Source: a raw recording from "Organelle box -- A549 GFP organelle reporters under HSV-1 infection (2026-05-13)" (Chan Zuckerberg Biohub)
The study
Live A549 human lung adenocarcinoma cells, each well carrying one of eight GFP-tagged organelle markers, were left uninfected or given mCherry-tagged herpes simplex virus 1 (HSV-1) and imaged on a spinning-disk confocal.

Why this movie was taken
It is one of 16 fields of well C5 (RAB11A marker, virus at MOI 3); 9 fields of uninfected well D5 are the control. The collection pairs organelle, virus, DNA and label-free views; this field was not chosen for what it shows. Top left: GFP-RAB11A, marking recycling endosomes (maximum projection, which may not span the cells' whole depth). Top right: phase reconstructed from brightfield, one plane. Bottom left: the virus's mCherry, which fills infected cells, one plane. Bottom right: Hoechst (DNA), one plane. Eight frames at 0, 3, 6, 9, 12, 15, 18 and 21 h after virus addition; 0.352 µm per pixel. Cells can move, divide or detach unseen between frames. Fluorescence is shown at gamma 0.7 with fixed contrast; the brightest parts can saturate. Bleaching, drift and focus are uncorrected. Fields of one well may overlap and are not independent replicates.

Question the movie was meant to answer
Do the RAB11A signal, cell shape, nuclei and viral mCherry change over 21 h after virus addition, and if so when and in which cells?

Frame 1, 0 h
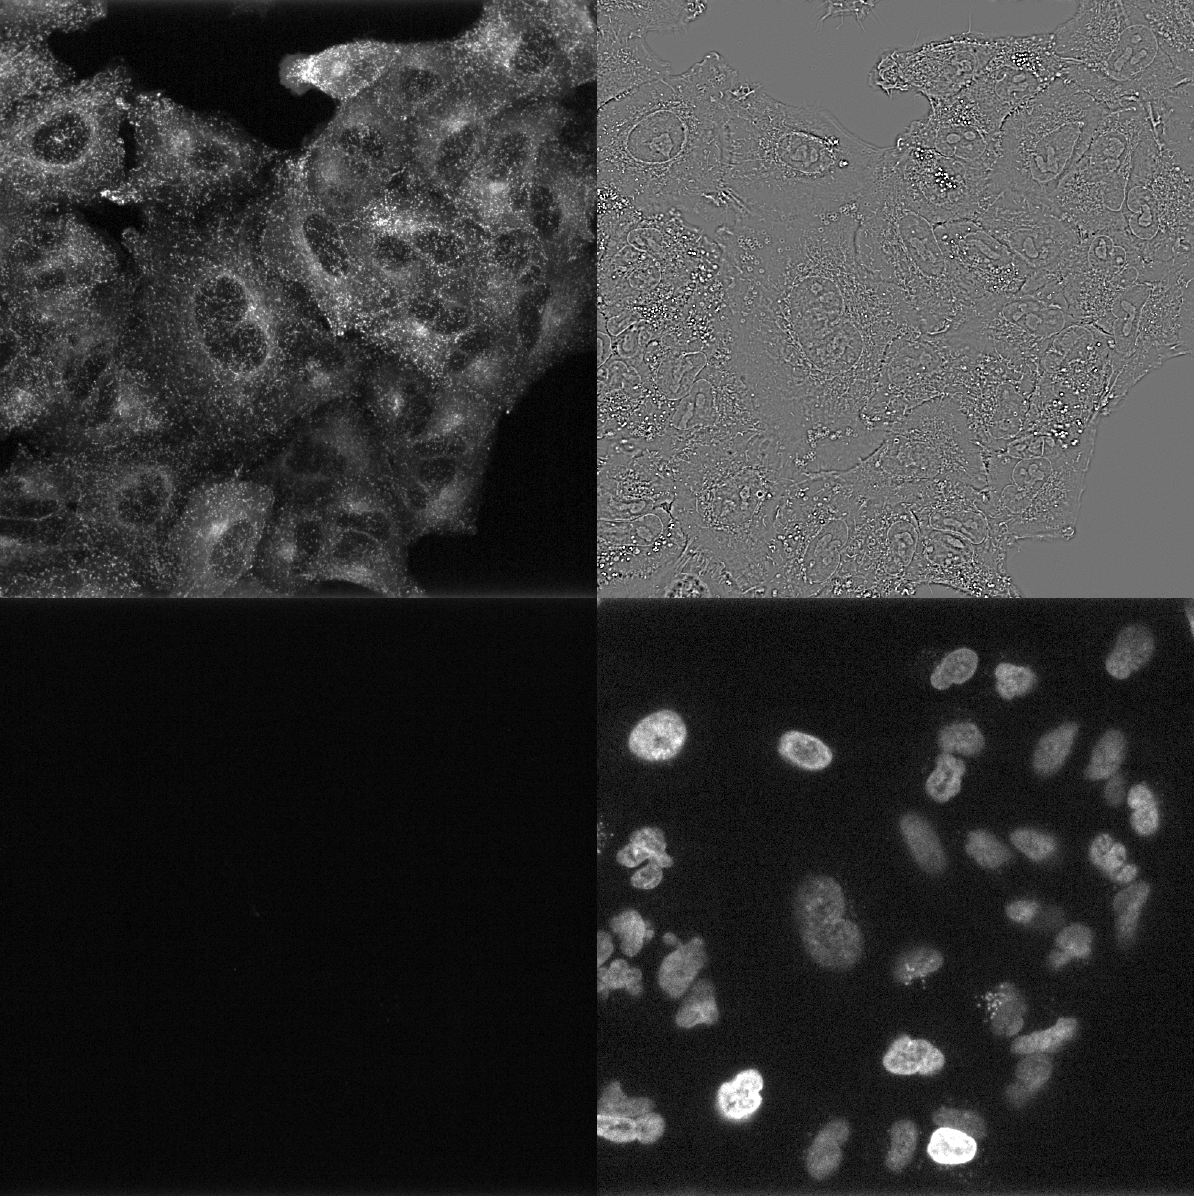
These A549 lung carcinoma cells form a flat epithelial-like sheet with open gaps, and each cell runs a membrane recycling loop. RAB11A, a small GTPase, sits on recycling endosomes and helps return internalised receptors and membrane to the surface, with motors carrying the vesicles between a store near the centrosome and the periphery. GFP-RAB11A fits that here: fine puncta are spread through the cytoplasm, many cells have a brighter patch beside the nucleus, and the nuclei are largely spared. Expression differs between cells.

HSV-1 delivers its genome to the nucleus, where it is transcribed and replicated and new capsids are built; these later acquire envelopes from cytoplasmic membranes. Other work implicates endocytic and RAB11-dependent membrane in that step, so the experiment asks whether recycling endosomes reorganise as infection proceeds.

At 0 h the cells look uninfected: mCherry is essentially at background, as expected before viral genes are expressed, though this cannot show whether virions have attached. Cells are spread, with visible nucleoli and some heavily granular cytoplasm. Hoechst shows intact nuclei, several lobed and one large central cell with a double or deeply bilobed nucleus, so irregular nuclei predate any viral effect. Uneven Hoechst brightness probably reflects DNA content, chromatin compaction, dye uptake and focal position.

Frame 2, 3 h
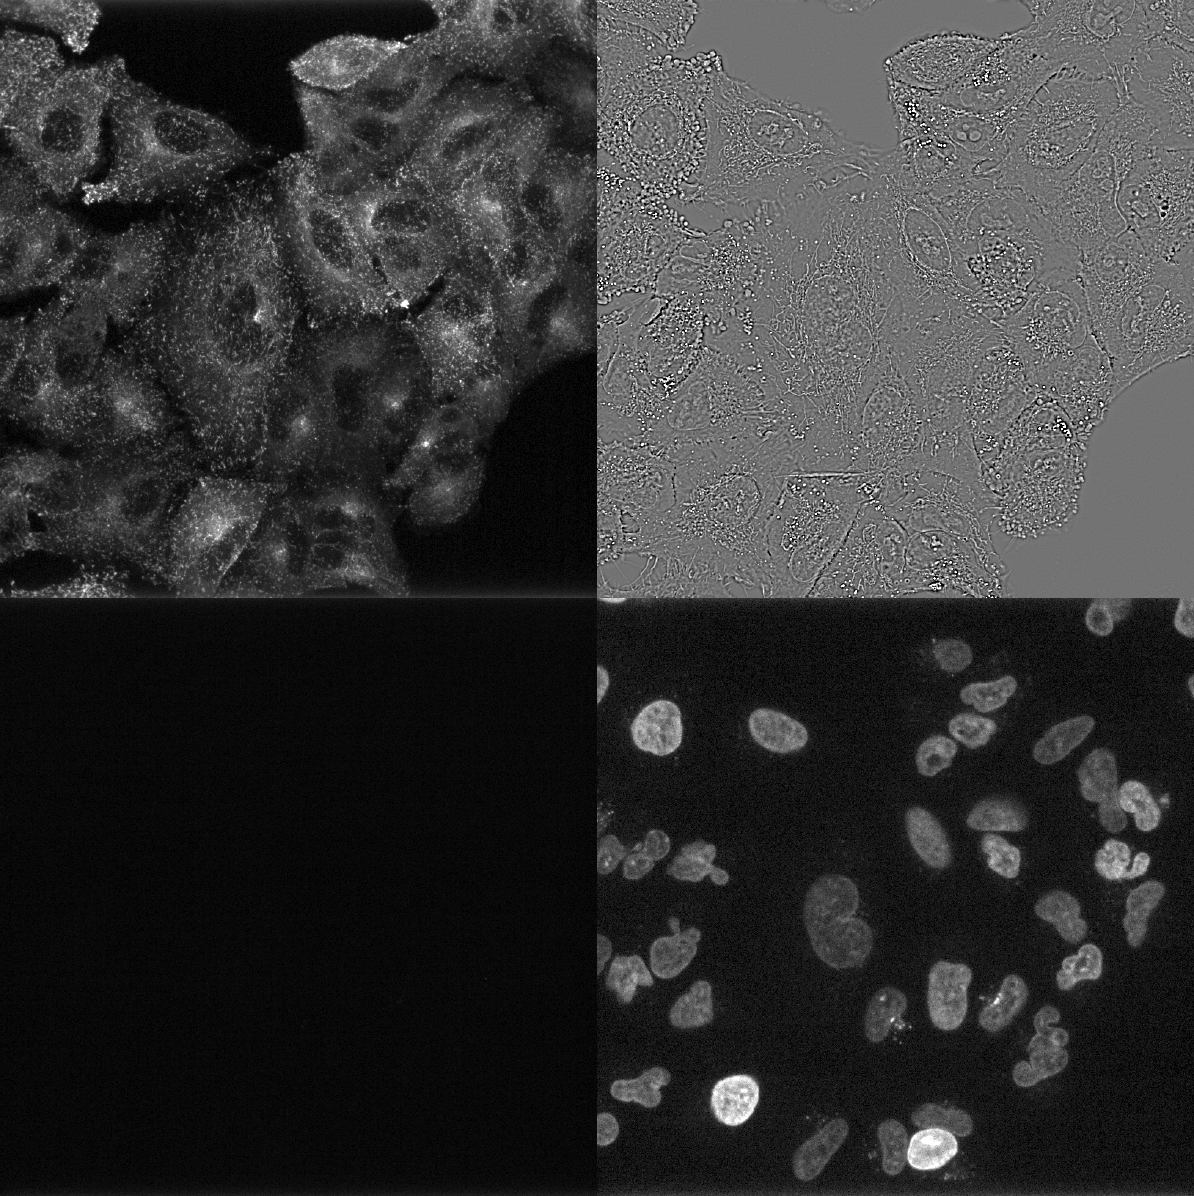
The cells show no diffuse mCherry above background at 3 h, so infection is not yet detectable here. Virions could already have entered and begun early transcription, because the reporter must be expressed, mature and accumulate before it is seen.

Some cells have already begun to pull in. The upper-left cell, flat and smooth at 0 h, now carries a fringe of small blebs; the cell at the lower-right free edge has lost its thin lamella and is beaded with blebs; and narrow gaps have opened between neighbours. The cell at the upper free edge has exchanged its ruffled protrusion for a smooth, lens-like outline. Net cover is still about 84% of the field. Ordinary A549 motility may account for some of this, but over the same interval three uninfected fields kept spreading into their open space, so raised cortical contractility after virus addition is a plausible alternative.

RAB11A endosomes remain punctate and dispersed. In the giant central cell, a compact bright RAB11A focus sits in the cleft of the nucleus, consistent with a pericentrosomal recycling compartment. Its lobes now look joined along one side, favouring one deeply folded nucleus over two. Nuclei are intact and more sharply resolved, probably through focus, so their clearer chromatin texture is not evidence of viral remodelling. The extranuclear Hoechst specks were present at 0 h.

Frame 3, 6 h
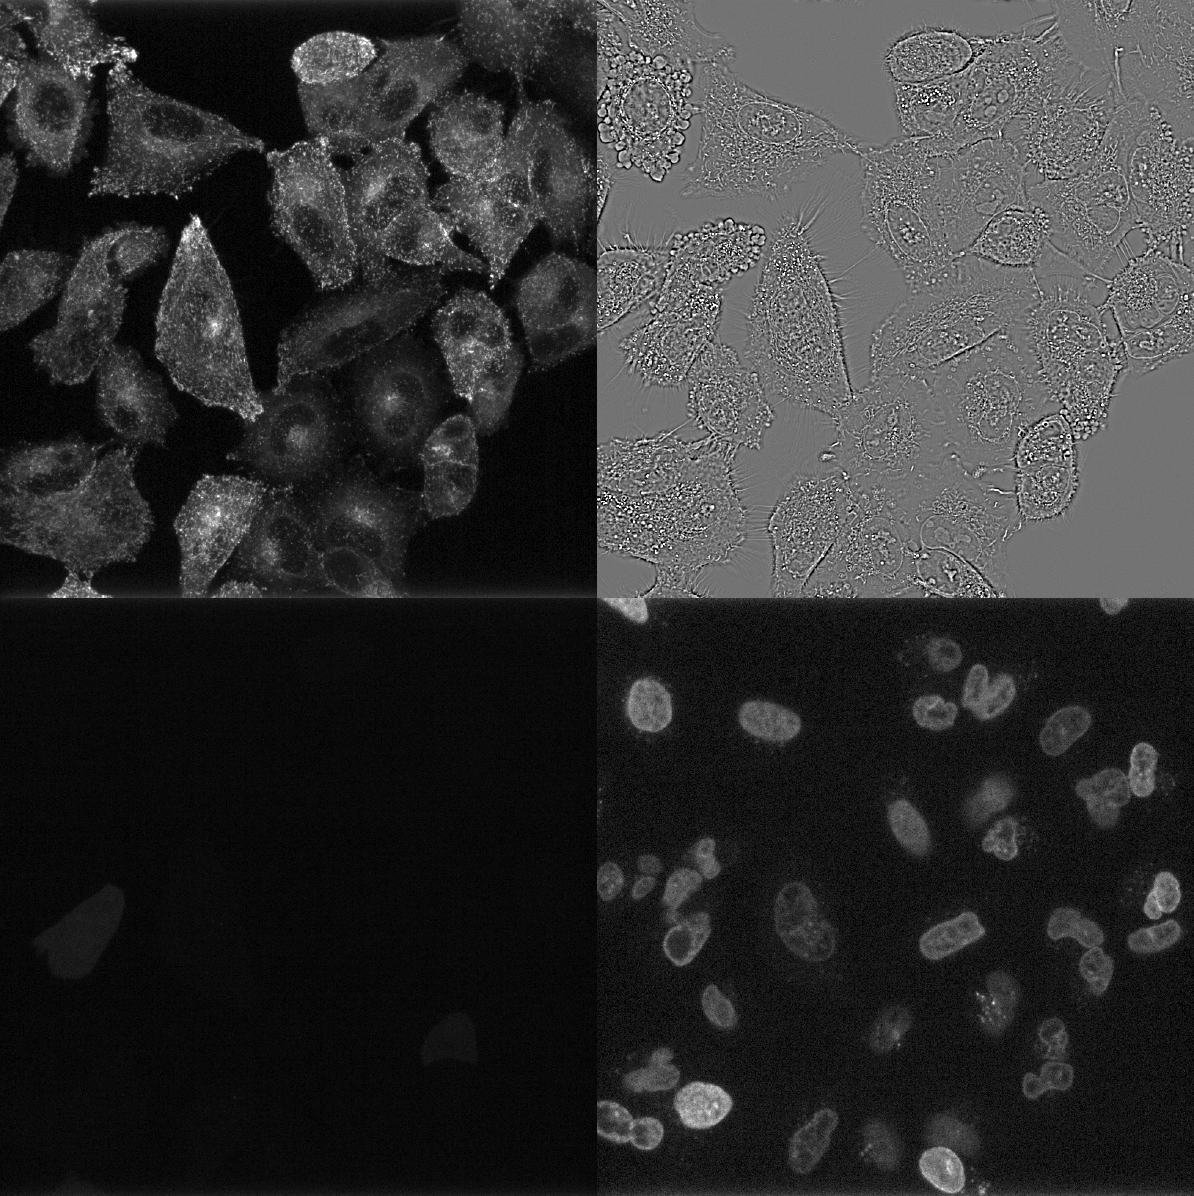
The first infected cells have now switched on detectable viral expression: mCherry faintly fills one elongated cell on the left, one of a contacting pair near the lower-right edge, and a cell partly out of frame at the lower edge. A bare trace shows in a few more, including the lens-shaped upper cell and the giant one. In the left cell the nucleus, solid at 3 h, now has a large Hoechst-poor interior with DNA pushed to a rim. A growing viral replication compartment displacing host chromatin would look like this, though a nuclear fold or enlarged nucleolus could too.

The larger change is contraction. Most cells have pulled in, breaking the sheet apart and leaving fine retraction fibres; cell cover falls from about 84% to 70-77% of the field. The giant central cell has narrowed to a kite shape, and two left-hand cells carry large blebs, suggesting cortical contractility. Uninfected fields do the opposite over these hours, spreading and closing their gaps, while other fields of the infected well contract alike. That ties contraction to the infected well, yet most contracting cells lack clear mCherry, so it may be an early effect of virus entry or immediate viral expression, or of something else in the inoculum.

RAB11A remains punctate with juxtanuclear foci; denser-looking signal probably reflects smaller, thicker cells.

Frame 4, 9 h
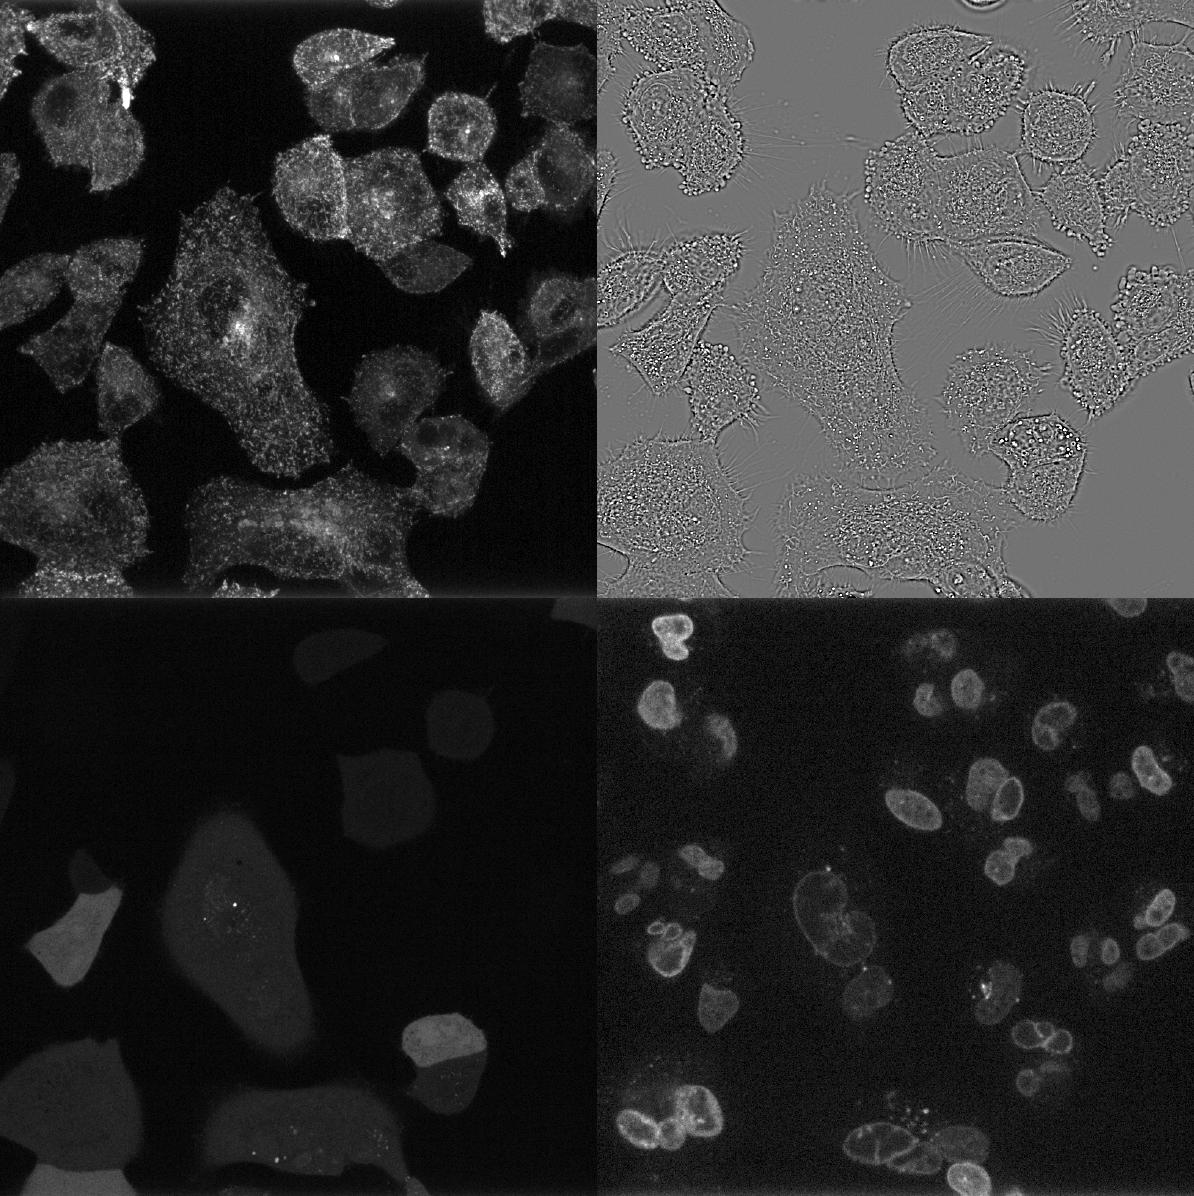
Viral gene expression has spread to many cells, and some neighbours have probably fused. mCherry has brightened in the cells positive at 6 h and now fills roughly ten more, including the giant central cell. It is already building structure: small bright foci lie over both nuclei of the giant cell, over the nuclei of a multinucleate cell below it, and in the dimmer partner of the lower-right pair, where replication or assembly sites would be expected if the mCherry is on a viral protein.

The giant cell has re-expanded, and its continuous cytoplasm now appears to hold a second nucleus. Below it, separate cells have given way to one broad cell with several nuclei in a row, even cytoplasmic mCherry and a shared RAB11A band. A broad lower-left cell likewise holds several nuclei in one even mCherry field and has lost an internal RAB11A border seen at 6 h. HSV-1 glycoproteins can drive such fusion, although wild-type HSV-1 rarely forms syncytia (PMC5962101); overlap or migration between frames remains possible.

More nuclei show Hoechst-poor interiors with DNA at the rim, strikingly in the giant nucleus, consistent with replication compartments displacing chromatin. The cell at the right edge is blebbing heavily with only a trace of mCherry, so shape change again leads the reporter. RAB11A keeps its focus in the giant nucleus's cleft, while peripheral endosomes look more like short rods, perhaps because the cell is flatter.

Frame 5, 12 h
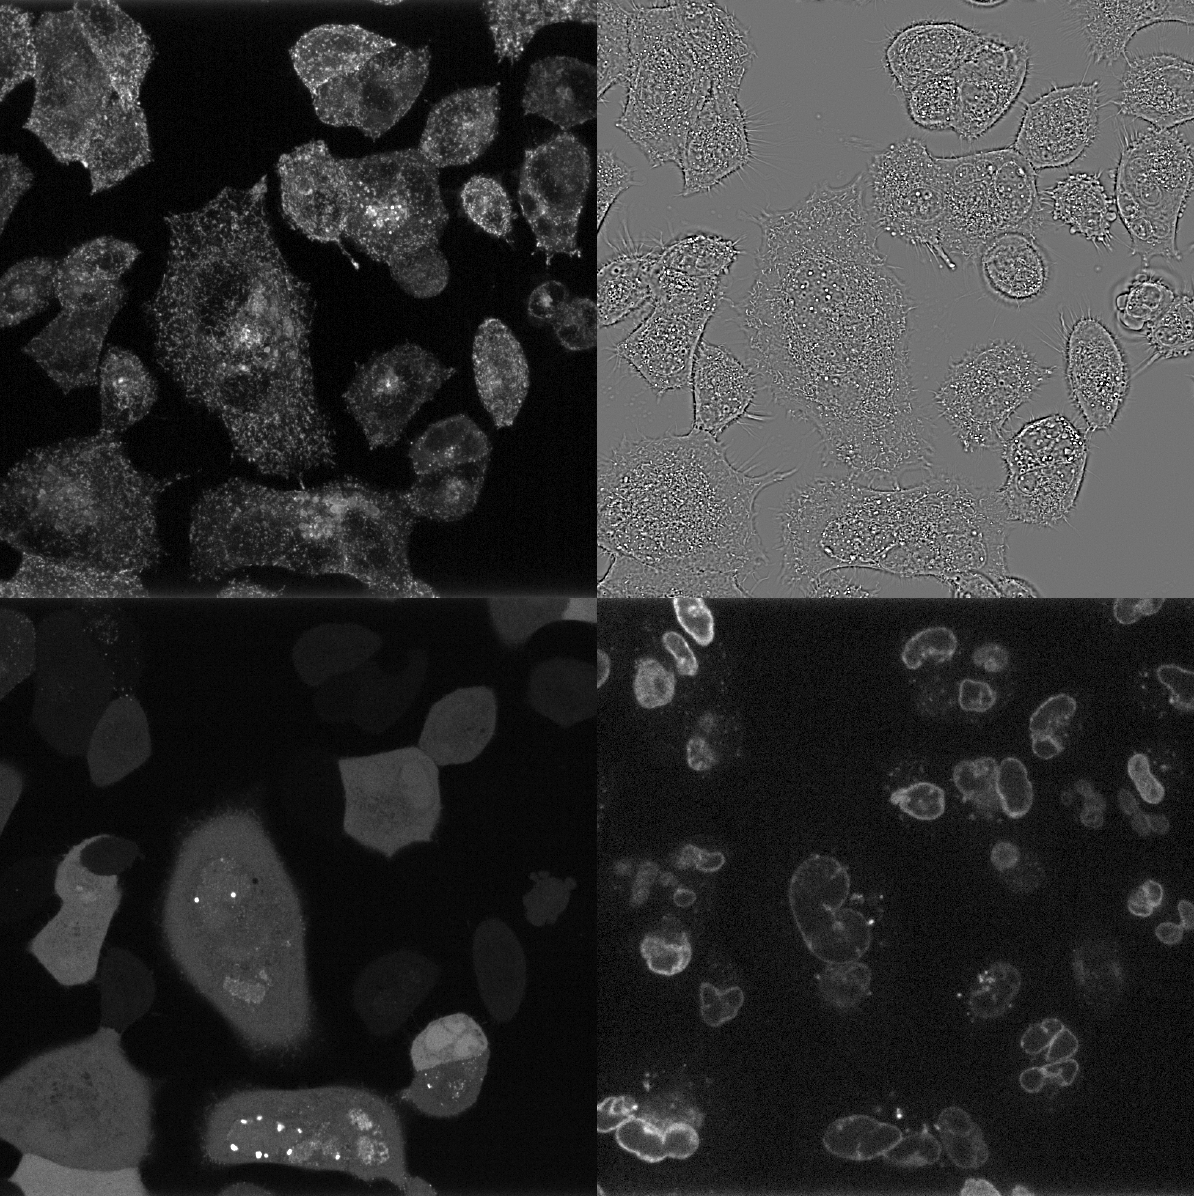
Infected cells are now well into viral gene expression, and the mCherry structures in their nuclei have grown. Most cells positive at 9 h are brighter and more neighbours have joined. In the giant cell, a textured mCherry patch coincides with its second nucleus and bright foci lie over the folded one. The multinucleate cell below has larger foci and lattice-like patches over its nuclei. In the bright lower-right partner and the upper-central cell, whole nuclei stand out slightly above the cytoplasm. These could be replication or capsid-assembly sites if the mCherry is on a viral protein, or aggregates of abundant protein. More nuclei show DNA pushed to the rim.

Recycling endosomes are gathering beside some nuclei. The upper-central cell, mostly dispersed at 9 h, now has a cluster of large RAB11A puncta as its mCherry rises, and the multinucleate cell has large rounded RAB11A bodies massed along its row of nuclei. Virus-driven trafficking toward envelopment sites is possible; ordinary pericentrosomal clustering is too.

The lower-right pair keeps a sharp mCherry boundary, about 2.5-fold brighter on one side, so these partners have not yet mixed their cytoplasm. At the right edge the cell already blebbing at 9 h has rounded up, and only now shows clear though faint mCherry, while another rounded cell remains negative.

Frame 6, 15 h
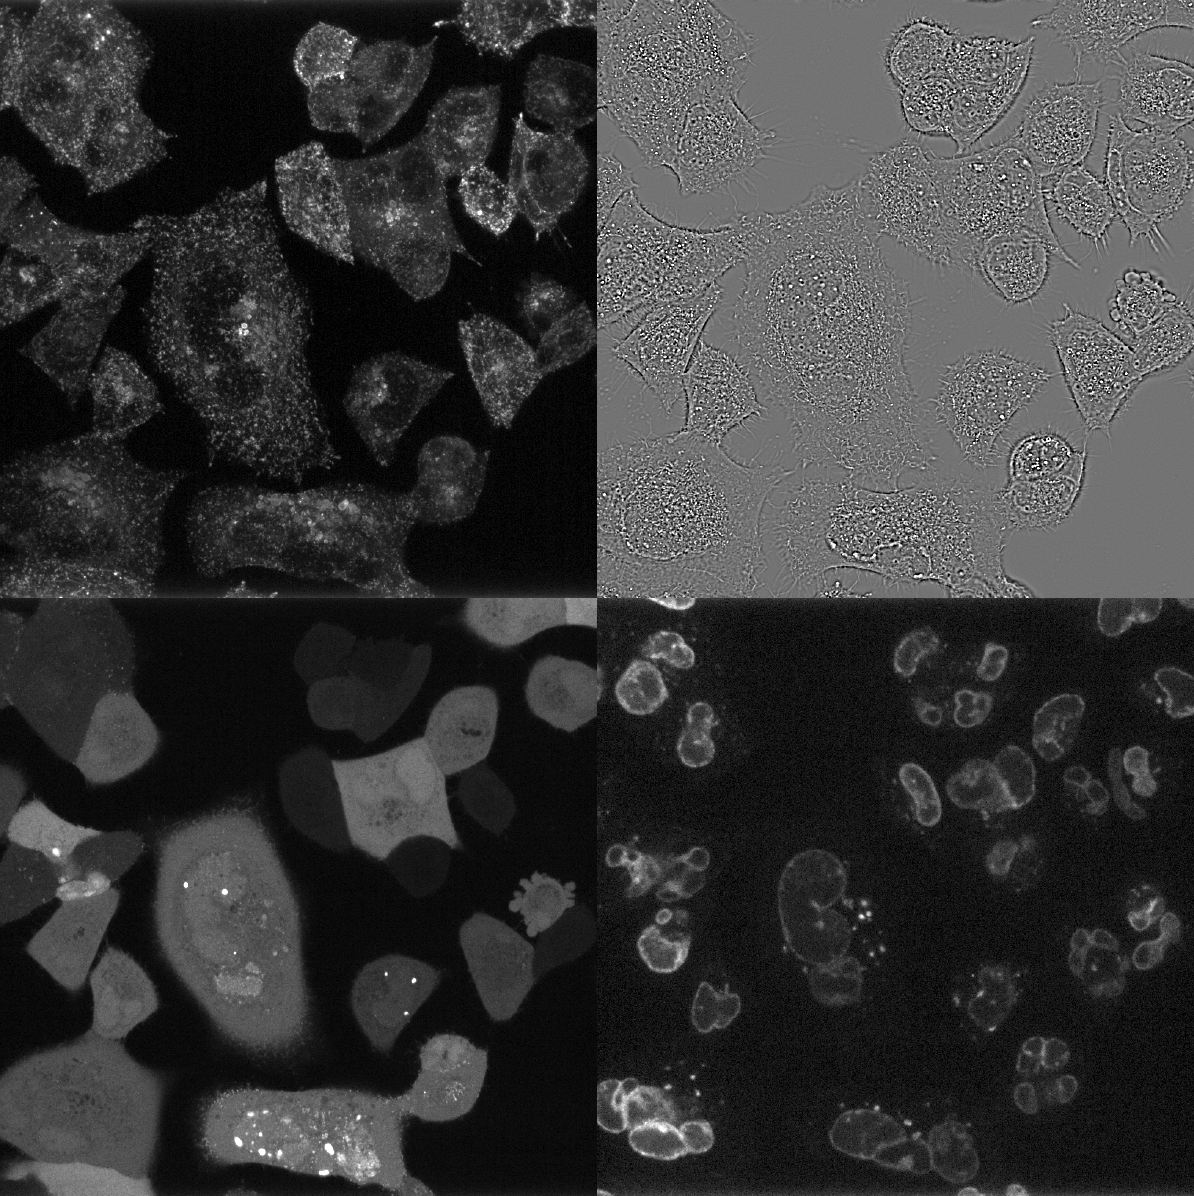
Infection is still spreading and deepening, and the lower-right pair now looks fused. Its 2.5-fold mCherry step has gone: signal fell in the brighter partner, rose in the dimmer one, and the two are now equal, as expected if cytoplasm mixed. A neck at a similar level joins them to the multinucleate cell, which may have joined too. Phase still shows two bulges with a line between them, so overlap is not fully excluded. Elsewhere, sharp boundaries persist, as around the bright upper-central cell.

Viral expression has risen in most cells. One dim cell right of the giant cell has gained three bright foci over or beside its nucleus, while the giant cell keeps its foci and textured patch, suggesting stable assemblies.

Several contracted cells have respread even as mCherry rose, so contraction was reversible in these cells rather than a steady slide toward death. The recovery is only partial: cell cover is up a few per cent since 12 h but still well below the 84% of the starting sheet, and the right-edge cell still blebs.

RAB11A endosomes show no uniform response: the upper-central cluster has become smaller and dimmer, whereas the giant cell's cleft now holds several large, bright RAB11A bodies, perhaps enlarged or clustered endosomes.

